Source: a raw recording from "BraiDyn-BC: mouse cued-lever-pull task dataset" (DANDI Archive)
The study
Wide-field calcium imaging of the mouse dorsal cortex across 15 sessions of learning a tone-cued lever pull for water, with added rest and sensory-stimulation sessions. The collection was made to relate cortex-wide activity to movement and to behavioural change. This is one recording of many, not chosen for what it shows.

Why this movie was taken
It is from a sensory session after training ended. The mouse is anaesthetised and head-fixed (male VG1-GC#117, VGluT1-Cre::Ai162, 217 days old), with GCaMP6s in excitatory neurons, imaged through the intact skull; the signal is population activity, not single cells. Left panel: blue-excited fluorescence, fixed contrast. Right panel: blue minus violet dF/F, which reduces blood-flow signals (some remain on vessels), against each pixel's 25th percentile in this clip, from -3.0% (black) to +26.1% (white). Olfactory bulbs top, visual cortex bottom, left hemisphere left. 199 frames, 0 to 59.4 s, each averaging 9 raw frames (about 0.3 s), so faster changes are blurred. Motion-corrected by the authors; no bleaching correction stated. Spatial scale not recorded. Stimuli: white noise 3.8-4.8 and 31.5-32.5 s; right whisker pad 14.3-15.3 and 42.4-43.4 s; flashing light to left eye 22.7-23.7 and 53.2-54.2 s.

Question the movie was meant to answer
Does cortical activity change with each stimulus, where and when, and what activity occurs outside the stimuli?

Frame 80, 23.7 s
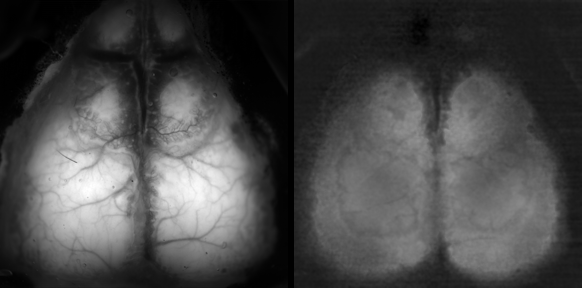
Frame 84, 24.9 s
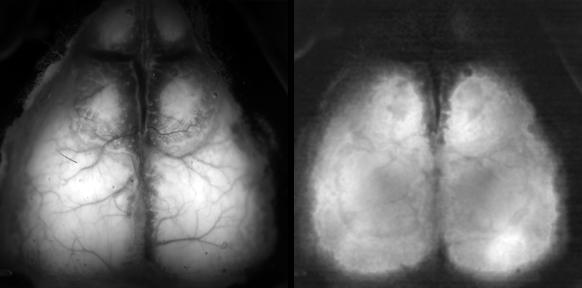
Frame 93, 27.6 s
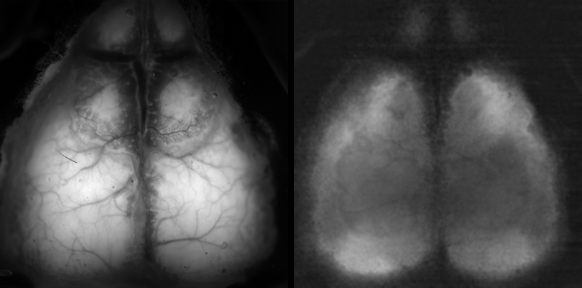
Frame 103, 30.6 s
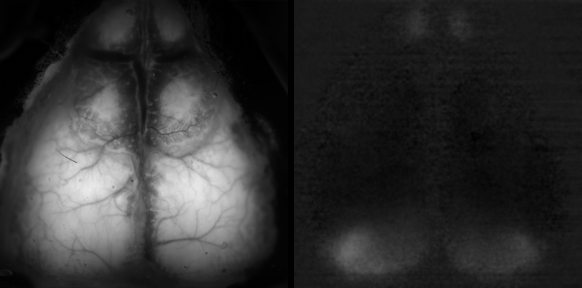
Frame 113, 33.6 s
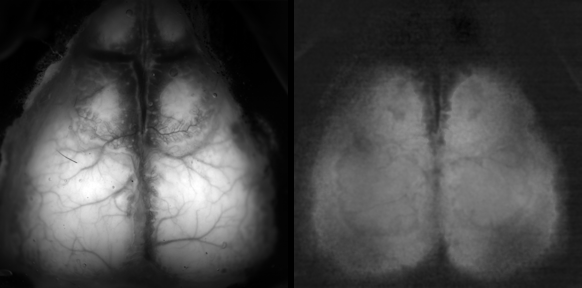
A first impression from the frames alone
The same light starts a cortex-wide state from rest but stays confined to visual cortex just after an active state. Seen: the first light arrives after more than 1 s of silence, and cortex-wide activity follows. The second arrives as the ninth active state is ending; visual cortex rises strongly but the rest falls silent for several seconds. Visual cortex had itself taken part in the ninth state, yet still responds. Inference: local sensory responsiveness may recover, or be preserved, while the rest of cortex cannot be recruited. The movie thus offers a natural contrast between local response and global ignition. Spontaneous coincidence at the first light remains possible.

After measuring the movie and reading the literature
One flash woke whole cortex, another only vision
In one anaesthetised mouse, one flash given in a quiet spell was followed by activity over the whole cortex starting from the visual area, and one flash given as such activity was fading excited only the visual area, by a similar extra amount; two flashes cannot show that the earlier activity made the difference.

First, what cannot be settled: the claim compares one light with one light. Sorting many lights by prior state needs the full sessions, which are not here. The evidence at hand goes partly against the stated mechanism.

Seen: this mouse's cortex alternates between silence and cortex-wide active states. The first light fell in silence. Right visual cortex, opposite the lit eye, rose first and the whole cortex followed one frame later. Of ten whole-cortex onset steps, only this one led from right visual cortex. Timing alone would be weak, because 25% of random moments in silence precede an onset by 0.6 s or less; the origin makes an evoked wave likely, about 90%.

The second light came 1.0 s after the peak of a spontaneous state. Visual cortex rose, frontal cortex fell to baseline, and no wave began until 58.8 s. The fall elsewhere is the ordinary end of a state, and matched no-light windows also usually show no new wave.

The local visual component peaked at 15.7% and 16.1%, and this survives other regression models and a held-out check. It is less equal in uncorrected blue fluorescence, 13.9 and 11.7, and the early parts differ. 'Similar' is fair; 'unchanged' is not shown. Both events are visible in the blue panel, so blood-flow subtraction did not create them.

Untested: why the second response stayed local. White noise at 3.8 s came at nearly the same phase, 0.8 s after a peak, and a new cortex-wide rise followed 1.3 s later; a further rise began at 45.9 s before shutdown was complete. The cortex therefore can be recruited just after an active state. Conversely, noise at 31.5 s in deep silence was followed by a wave only after 1.5 s. I give refractoriness about 40% and chance variation about 45%.

In two other anaesthetised mice the rule repeats in 0 of 2 movies. Mouse #60 gave visual-only responses to both lights, one from a low state; mouse #124 has no clean case. Their activity is faster and smaller, so these are weak tests. The late local response appears at 6 of 6 lights over the three movies, the early one at 5 of 6.

The source paper averages trials and, in passages read, does not split by state. The central idea is published: light-evoked posterior waves that depend on time since the last wave, and additive visual responses in awake mice. This is a single-movie illustration of known physiology.

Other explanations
A. Chance variation in triggering, unrelated to time since shutdown: about 45%. For: 1 v 1; after light 2 the median matched no-light frontal change was -3.7 and observed was -4.1. Noise at 31.5 s in deep silence was followed by an onset only after 1.5 s, so rest does not guarantee prompt ignition by any stimulus.
B. Light 1 met a spontaneous wave: about 10%. For: 25% chance by timing in silence, and 11-13% of matched windows gave as large a frontal rise. Against: unique origin.
C. Modality difference (noise can re-ignite when light cannot), or anaesthetic depth drifting: not testable here.
D. Adaptation of the visual response: unlikely on corrected data (15.7 v 16.1); uncorrected blue shows a 16% lower peak for light 2 (13.9 v 11.7), so a modest drop is not excluded.
E. Artefact of processing. Violet subtraction or per-pixel baseline did not create it: both events are in the blue panel. Stray light: response outlasts the light. Averaging to 0.3 s blurs latency and could hide faster spread, but not the 0.3 s V1 lead. Excerpting 60 s of a 15 min session limits n and could have chosen an unrepresentative pair.

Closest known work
PMC9722264 (opened, passages), Schwalm et al. 2022, nearest. Same: anaesthetised mice, light or somatosensory stimuli, wide-field calcium; in slow-wave state light evokes waves that begin posteriorly and spread; success depends on time since the last spontaneous wave (>90% from 2 s); a primary response in the sensory area precedes the global wave. Different: other anaesthesia, brief stimuli; in the passages read, no measure of local V1 response when the wave fails. Light 2, 2.5 s after onset, is past their 2 s limit, which goes against simple transfer of their rule.
PMC6510533 (opened, passages), Shimaoka et al. 2019: visual responses add to bilateral ongoing activity; awake, task-engaged mice.
PMC3382731 (abstract only): human fMRI, largely linear addition.
Left as new: at most a similar local response with and without global spread in one mouse, one trial each.

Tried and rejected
Extra silencing by light 2: rejected, the fall is ordinary. Absolute refractoriness: rejected, re-activations at 5.1 and 45.9 s; the first may have been aided by noise. Exact equality of local response: not kept, since early parts and uncorrected peaks differ. Prompt ignition from rest by any stimulus: rejected by noise at 31.5 s. The two whisker stimuli fell during active states and cannot test the rule. Matched windows overlap, so fractions are descriptive, not P values. Kuroki 2018 and Stroh-type papers were not found in the open set.

